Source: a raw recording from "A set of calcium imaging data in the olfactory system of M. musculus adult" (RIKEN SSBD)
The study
A collection of two-photon GCaMP recordings from olfactory sensory neurons and mitral/tufted cells in living adult mice, under controlled nasal airflow and odor. Series vary airflow rate, odor, dilution, and periodic versus continuous airflow.

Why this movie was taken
It is one trial of many, not chosen for what it shows. The mouse is tracheotomized; the field is olfactory bulb mitral/tufted cells (dendrites in glomeruli, inferred) with GCaMP3, brighter when calcium rises. Benzaldehyde 1:100 (inferred from the label) lasts 12 s; onset about 55 s is inferred, not recorded, putting the end near 67 s. Artificial sniffing, one cycle per 0.6 s (inferred). Both panels show the same 441 x 24 µm strip. Top: fluorescence. Bottom: dF/F against the 48-53 s mean; black no change, red +30%, yellow +80%, white +150% or more, blue -25%, cyan -50%. Frames are 0.102 s apart, each a mean of 3 scans, covering 48.0-75.8 s of an 81 s recording. The dF/F is blurred, its scale can clip, and motion and bleaching are uncorrected.

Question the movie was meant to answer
Does fluorescence along the strip change around the odor period, where, in which direction, and with what timing relative to odor and sniff cycles?

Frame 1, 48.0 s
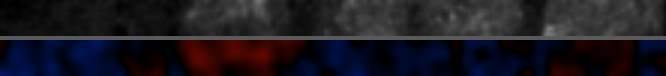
Mitral and tufted cells, the output neurons of the olfactory bulb, send their apical dendrites into glomeruli, where each tuft is driven by axons of sensory neurons that share one odorant receptor. GCaMP3 in those dendrites brightens as calcium enters during synaptic drive and spiking. The strip appears to cross about four glomeruli: brighter patches of neuropil, each roughly 50-80 µm wide, separated by dim gaps that probably hold periglomerular cells and vessels. A dim stretch at one end has little labelled dendrite or lies out of focus.

Because the trachea is cut, a pump rather than breathing draws air through the nose, about every 0.6 s. In other work, sensory neurons respond to airflow as well as odor, and local inhibitory neurons shape or suppress the output cells. Benzaldehyde, due near 55 s, tests which glomeruli are excited, inhibited or unaffected, and whether they follow the sniffs.

For now the bulb is in its pre-odor state, though not silent. The glomerulus bordering the dim stretch sits about 5-10% above its own baseline mean across most of its width, while its neighbours stay within about 5% of theirs. This is probably spontaneous or airflow-driven activity confined to one glomerulus; a single frame cannot tell these from motion or early bleaching.

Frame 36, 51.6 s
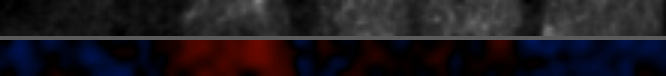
The two glomeruli nearest the dim stretch are being driven by the pump before any odor is due. Calcium in the dendrites of the one beside it rises and falls about 12% either side of its mean with every 0.6 s sniff, and the second glomerulus does the same but peaks about 0.1 s earlier. The swing is as large in one cycle as in the next, so these cells already carry a steady airflow rhythm. In other work too, the bulb's excitation and inhibition follow respiration without odor (PMC5179112), and sensory axons lock to sniffs (PMC7378796).

The dim stretch pulses faintly, by about 3-4%. The third and last glomeruli hardly follow the sniffs, with any modulation near 1%, and their flatness in the same frames argues against tissue motion or changing laser power as the source. Airflow sensitivity therefore probably belongs to particular receptor types. The 0.1 s offset between the two neighbours may come from different receptor delays or local inhibition, since the sensory input itself is not recorded.

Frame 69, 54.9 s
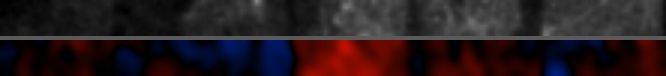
The airflow rhythm in the two glomeruli nearest the dim stretch continues unchanged up to the expected odor. Both swing about 11-12% either side of their means with every 0.6 s sniff, and the second still leads by about 0.1 s. When one has begun its next rise while the other is still low, they briefly have opposite signs, as now: dendrites of the second are at about 15%, their usual sniff peak, and those of the glomerulus beside the dim stretch are just below baseline and about to rise. This is a phase difference within one sniff, so it is not evidence that one glomerulus is inhibiting the other.

The rhythm has neither grown nor faded since 48 s, which argues against bleaching or a slow change of state in these cells. The third and last glomeruli remain almost flat, and the dim stretch only weakly modulated. Nothing in this interval suggests that benzaldehyde has arrived.

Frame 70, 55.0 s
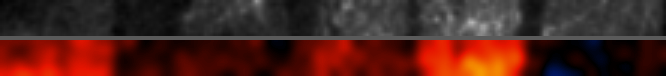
Two glomeruli switch on together within about 0.1 s, probably the first sniff to carry benzaldehyde to their receptors. The third glomerulus from the dim stretch goes from near baseline to about 40% on average, more in its core, and its dendrites visibly brighten in the raw fluorescence. The dim stretch rises to about 25% and stops at a sharp edge, so it probably contains a faint or out-of-focus glomerulus.

So fast a rise suits a synchronous burst of sensory input that makes many mitral and tufted dendrites spike together. The last glomerulus stays near baseline, and both rises end at glomerular borders, arguing against a strip-wide focus shift. The third glomerulus barely followed the preceding sniffs, so airflow alone is an unlikely cause, and the timing matches the inferred odor onset.

The second glomerulus holds at about 15% and the one beside the dim stretch recovers to slightly above baseline. Both values lie within their usual sniff cycle, so neither yet shows an odor response or inhibition.

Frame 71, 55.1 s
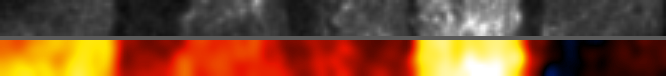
The mitral and tufted dendrites in the two leading glomeruli are still accumulating calcium, so the burst that began one frame earlier is building. The third glomerulus from the dim stretch more than doubles its response, to about 100% and 150% or more at its core. The dim stretch reaches about 60-90% and brightens clearly in raw fluorescence, so it is better read as a glomerulus with low resting signal than as sparse tissue. Continued spiking and GCaMP3's lag behind calcium could both contribute to this climb.

Both responses now exceed anything before the odor, which strengthens the case for benzaldehyde over airflow alone. The glomerulus beside the dim stretch joins about 0.1 s later, at roughly 35-40%. It is due for its ordinary sniff peak, but this is more than twice its pre-odor peaks of about 15%, so odor has probably added to the airflow drive. The second glomerulus changes little, to about 20%, and the last stays near baseline, as expected if their receptors respond poorly or later, or local inhibition holds them down. The gap beside the dim stretch rises to about 20%, which may be scattered light or a weak response of its own.

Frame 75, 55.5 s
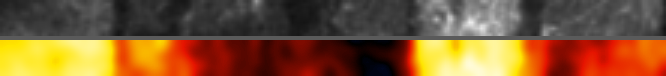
The first odor burst has passed its peak in the strongly driven glomeruli, while other tissue is only now being recruited. Dendrites in the third glomerulus exceed 150% around 55.2-55.3 s, then ease to roughly 100-130%. The dim-stretch glomerulus crests slightly later, above 100%, and falls only a little, so spiking has probably slackened as this sniff's drive fades, with GCaMP3 decay slowing the visible decline.

The glomerulus beside the dim stretch peaks near 50% at 55.2 s and drops to about 10-15%; the second glomerulus returns to baseline, slightly below in places. These brief responses suit sniff-locked input, perhaps curtailed by local inhibition.

The last glomerulus climbs steadily to about 30-45%, so it is delayed rather than unresponsive, probably through weaker receptor drive or early inhibition. The gap beside the dim stretch also keeps rising, to about 60%, while its neighbours fall, so scattered light is an inadequate explanation; faint periglomerular or out-of-focus processes may contribute.

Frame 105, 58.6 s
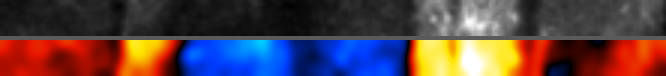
Benzaldehyde now divides the strip into excited channels that pulse with the sniffs and two that fall silent. The glomerulus beside the dim stretch and the second one fall about 15% below baseline by 56.0 s and deepen to about 30% and 23%, values that understate the loss because detector offset remains in the scale. Their 0.6 s airflow rhythm also disappears, from about 12% to under 1%. A focus shift would not erase a rhythm from fluorescence that remains, so the cells' airflow-driven firing has probably stopped. Periglomerular, short-axon or granule cells could silence them, or odor could reduce their sensory input.

The third glomerulus pulses with every sniff, peaking near or above the 150% ceiling and now in a trough. The dim-stretch glomerulus peaks with it while adapting, its sniff peaks falling from about 120% at 55.8 s to 45-50%. The last glomerulus peaks near 45-50% at 56.6 s and fades to about 20%.

The small unit beside the dim stretch also follows each sniff, but peaks about 0.3 s after its neighbour, nearly in antiphase. It probably holds its own small or partly sampled glomerulus, with later input or sniff-timed inhibition. Its peaks ease from about 85% to 60%.

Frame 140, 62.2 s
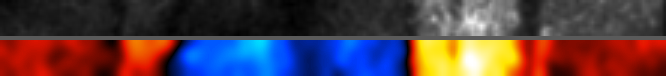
Benzaldehyde's channels have settled into a repeating sniff cycle. Dendrites of the third glomerulus swing about 25% either side of roughly 120%, their core touching the 150% ceiling, once every 0.6 s, so each sniff renews the drive and GCaMP3 decays only partly in between. The dim-stretch glomerulus peaks at the same time, between about 15% and 45%, and its cycle mean stays near 30% after the earlier adaptation. The last glomerulus is now a clear follower too, swinging about 6% around 17-18% and peaking about 0.1 s after the third. Before odor it showed no such rhythm, so its sensory neurons or its excitatory relay now receive odor on each sniff.

The small unit beside the dim stretch keeps its near-antiphase rhythm while weakening, its peaks slipping from about 55-60% to 35-40%. Receptor adaptation or growing inhibition could explain that.

The two suppressed glomeruli stay about 30% and 24% down, with almost no sniff rhythm and no rebound. Their inhibition is therefore probably maintained throughout the cycle by odor-driven interneurons, although a lasting loss of sensory input would look the same.

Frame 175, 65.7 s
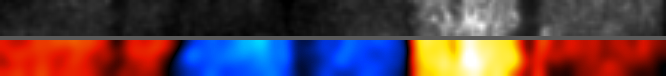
Benzaldehyde still drives the same sniff-by-sniff pattern, with only slow changes in strength. The dim-stretch glomerulus and its small neighbour alternate within each 0.6 s cycle, one peaking about 0.3 s after the other, so brief opposite changes between them are the two halves of a sniff rather than a lasting switch. Averaged over whole cycles, the dim-stretch glomerulus gains a little, its peaks rising from about 44% to 50%, while the small unit's peaks ease from about 38% to 30%. This is a gradual drift, without a step. Recovery from adaptation in one receptor channel and continued adaptation in the other could produce it, as could a small change in mutual inhibition.

The third glomerulus holds its pulsing plateau, its troughs slightly deeper than before, so each sniff still refills its dendrites while somewhat more calcium clears between sniffs. The last glomerulus keeps its weaker rhythm, about 7% either side of 18%, peaking just after the third. The two suppressed glomeruli remain down and almost free of sniff rhythm, which requires continuing inhibition or reduced input.

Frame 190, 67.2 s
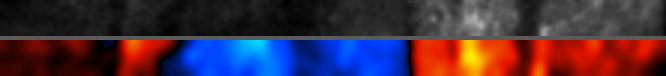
Benzaldehyde drive is probably ending: the excited glomeruli lose calcium where another sniff-driven peak was due. The dim-stretch glomerulus and the third one pulse normally at 66.1 and 66.7 s, to about 55% and 135%, with a trough between, as they have on each sniff of the odor period. By 67.2 s they fall to about 6% and 43%, well below every odor-period trough, and the rise that should lead to the next peak near 67.3 s is absent. The timing fits the inferred odor offset, so spiking has probably slackened as the receptors lost odor.

The small neighbour of the dim-stretch glomerulus, which peaks half a cycle later, still makes its peak at 67.0 s, to about 35%, before starting down. Its later response to each sniff explains why it seems to outlast its neighbour, whether the delay lies in its receptors or in inhibition.

The two suppressed glomeruli stay about 32% and 24% down, so their inhibition, or reduced input, outlasts the first loss of excitation. The last glomerulus pulses again to 20-25%.

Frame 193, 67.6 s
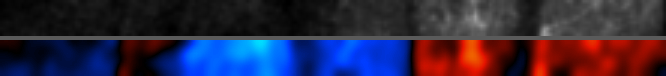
The excited glomeruli are emptying of calcium with no new sniff-driven peak, which strengthens the case that benzaldehyde has ended. Dendrites of the third glomerulus decline at every step, from about 40-50% to 25-30%, and the core from about 80% to 45%. Halving in about 0.4 s without an upturn over two-thirds of a sniff cycle suits GCaMP3 decay after spiking slackens, though one weak sniff is not excluded.

The small neighbour of the dim-stretch glomerulus now falls too, from about 40% to 10%, so its earlier antiphase relation has broken down, as expected if both were losing odor drive. The dim-stretch glomerulus slips slightly below baseline, starting on the side near that neighbour, perhaps as lingering inhibition is unmasked.

The two suppressed glomeruli do not rebound, and the one beside the small unit deepens slightly. Interneuron inhibition probably outlasts the excitation, or their airflow-driven input has not recovered. The last glomerulus fades only slightly, to about 20%, arguing against strip-wide dimming.

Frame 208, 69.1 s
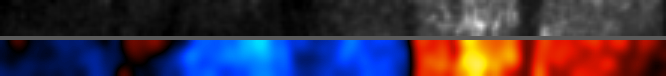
The third glomerulus from the dim stretch resumes pulsing after missing only about one sniff, and its pulses grow. Its dendrites reach about 30% at 67.9 s, 43% at 68.6 s and 57% at 69.1 s, falling to 13-20% between, with the core climbing to about 80%. The 0.6 s spacing and the timing within the cycle match its odor-period pulses, so air is again delivering excitation on each sniff. Before the odor this glomerulus hardly followed airflow, so residual benzaldehyde is more likely than plain airflow. In other work, transients just after odor were put down to incomplete clearance from the nose (PMC6597857). Growth over three sniffs would also need something like recovering receptor sensitivity or waning inhibition.

The dim-stretch glomerulus does not regain its peaks and settles about 10% below baseline, perhaps because its receptors need more odor or inhibition lingers. Its small neighbour makes only faint pulses, under 10%, now in time with the third glomerulus. The last glomerulus stays near 15-20% with a weak rhythm. The two suppressed glomeruli remain about 34% and 24% down without clear sniff-locked recovery, consistent with persistent inhibition or reduced input.

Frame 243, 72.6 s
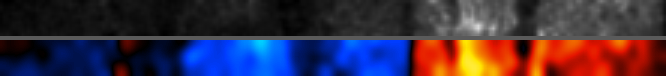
The excited and silenced channels begin to come back toward each other about 4-5 s after the inferred odor end. The third glomerulus still pulses with each 0.6 s sniff. Its core peaks near 85% at first and about 100% at 70.9 s, then settles near 70%, with troughs of 40-50%. GCaMP3 decay alone could not keep making fresh pulses this long, so its sensory input continues, probably from residual benzaldehyde, and now seems to wane.

The second glomerulus shows the first sign of release. From about 71 s small peaks return 0.6 s apart, each a little higher, from about -20% to -18%, and the glomerulus beside the dim stretch eases from 33% to about 28% down. A regained sniff rhythm suggests that airflow drive is starting to overcome the inhibition, although both remain far below their pre-odor swing.

The small unit loses its faint pulses and settles just below baseline. The inner part of the last glomerulus climbs from about 20% to 40% while its outer part stays near 15-20%. The tissue is sliding slowly by a micrometre or so over this interval, so that local rise may owe something to new dendrites entering focus.

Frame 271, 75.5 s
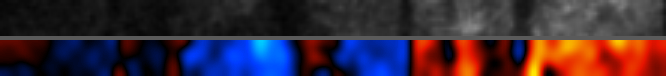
The two suppressed glomeruli are slowly recovering, and the third still answers each sniff. The glomerulus beside the dim stretch lifts from about 31% down to 20-28%, and the second from about 20% down to 11-20%. Both regain a 0.6 s rhythm, though at only 2-3% against 11-12% before odor. The rhythm and the mean return together, as expected if inhibition is waning and airflow drive is reappearing; a slow focus change alone would not restore the beat. The gap between the two also returns to baseline, perhaps with their outlying dendrites.

The third glomerulus's core peaks near 60-70% and falls to 25-40% once per sniff. The low values at 73.6 and 75.5 s are troughs in that series, so its drive persists, declining slowly. The trough at 75.5 s is a little deeper, and the fine dendrites blur across the third and last glomeruli at the same moment, so brief motion probably adds to it.

The last glomerulus stays raised at about 25-40% without a steady sniff rhythm. Its texture has moved by several micrometres and no longer matches the pre-odor dendrites well, so a focus shift may contribute to this late elevation.

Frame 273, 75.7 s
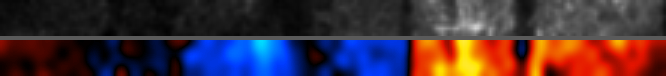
The third glomerulus from the dim stretch regains its excitation within 0.2 s, as the next sniff arrives. Its core climbs from about 23% to 63% and its flanks from about 5-15% to 30-50%, back to its recent sniff peaks and one 0.6 s cycle after the peak before. A fresh sniff-driven volley from its sensory axons probably produces most of the climb, which continues at 75.7 s after the dendrites' fine texture has already returned. Because that texture sharpens abruptly at 75.6 s, recovery from a small movement probably explains part of the first step.

The last glomerulus slips slightly, so the rise is not strip-wide. The dim-stretch glomerulus has returned to its baseline, with small sniff-timed changes only.

The two suppressed glomeruli dip a few percent, to about 27% and 19% down, the falling phase of their small returning rhythm, which peaked earlier in the cycle. Some 8 s after the inferred odor end, the excited-suppressed pattern persists but is fading. Lingering odor best suits the third glomerulus; waning inhibition or recovering airflow input suits the suppressed ones.

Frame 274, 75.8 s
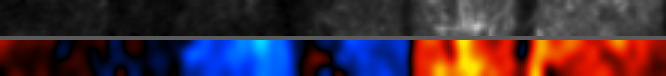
The output channels hold their state over this last 0.1 s. Dendrites of the third glomerulus from the dim stretch are just past a sniff peak, with the core near 57% and flanks about 25-40%, and their fine texture stays sharp. The loss at 75.5 s fell where a sniff trough was due and has reversed, so input to this glomerulus is still arriving with each cycle. The last glomerulus stays raised at a little under 30%.

The glomerulus beside the dim stretch is about 28% down, a change within its small regained rhythm, so this is not evidence of new inhibition. The second glomerulus is about 16% down, clearly less than in its deepest suppression.

Nearly 9 s after the inferred odor end, the dim-stretch glomerulus is back at baseline, but the movie stops before the third settles or the two suppressed channels recover fully. Persistent sensory drive, probably from residual odor, and slowly waning interneuron inhibition could hold this pattern. A later odor end cannot be excluded because the valve was not recorded, and slow focus drift may still colour the last glomerulus.

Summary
Mitral and tufted dendrites fill glomeruli, each driven by sensory axons sharing one receptor and restrained by local interneurons; GCaMP3 reports their calcium. Before odor, the glomerulus beside the dim stretch and the second one pulsed about 12% either side of their means with every 0.6 s sniff, the second leading by 0.1 s, while the third and last hardly moved. At 55.0 s the third glomerulus and the dim stretch, itself a faint glomerulus, switched on within about 0.1 s, reaching 150% and about 120%. The glomerulus beside the dim stretch rose to about 50% and the second to 30%, then both fell below baseline by 56.0 s and lost their sniff rhythm, settling about 32% and 24% down. The third, dim-stretch, small and last units pulsed with each sniff throughout the odor. The dim stretch adapted to a mean near 30%; the third stayed above 110%. The last full pulse came at 66.7 s. The dim stretch then fell just below baseline, but the third resumed smaller pulses from 67.9 s. From about 71 s the suppressed pair began to recover, rhythm and mean together, incompletely by 75.8 s.

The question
Mostly yes. Third, dim-stretch, small and last units are excited; the two glomeruli between are suppressed, with changes meeting at glomerular borders. Onset at 55.0-55.1 s and loss of drive after 66.7 s match the inferred 12 s odor, though no valve signal confirms it. Sniff coupling is clear at 0.6 s: during odor the dim stretch and third peak together, the last about 0.1 s later, and the small unit about 0.3 s later, nearly in antiphase. Odor adds this rhythm to the third and last, which barely had it, and removes it from the two airflow-driven glomeruli. The pump phase was not recorded, so these times are relative only. The dF/F sizes are understated by detector offset and clip at 150%. The tissue slid about 2 µm near 55-58 s and a few more after 69 s, so the last glomerulus's late rise may be partly focus. One trial without an odor-free control leaves some doubt.

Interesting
1. Benzaldehyde erases the airflow rhythm from the only two strongly airflow-driven glomeruli, after one brief excitation. Slower interneuron inhibition may overtake weak sensory drive, or odor may reduce their receptors' airflow response (the loss is clear, high confidence; the mechanism is a guess). In other work strong lateral inhibition came from only a handful of glomeruli (PMC6367436). Sensory-axon imaging, or blocking GABA receptors, would separate the two.

2. The third glomerulus pulses for nearly 9 s after the inferred odor end although it barely followed airflow before. Residual odor is likely (moderate confidence); its growth from 67.9 to 70.9 s may reflect recovering sensitivity. Recording odor at the nose and longer trials would test this.

3. The dim-stretch glomerulus and its small neighbour fire about half a sniff apart for the whole odor period. Different receptor latency or sniff-timed inhibition could set this (timing high confidence, cause low). Changing the sniff rate would help: a fixed delay suggests latency, a fixed phase suggests circuit timing.

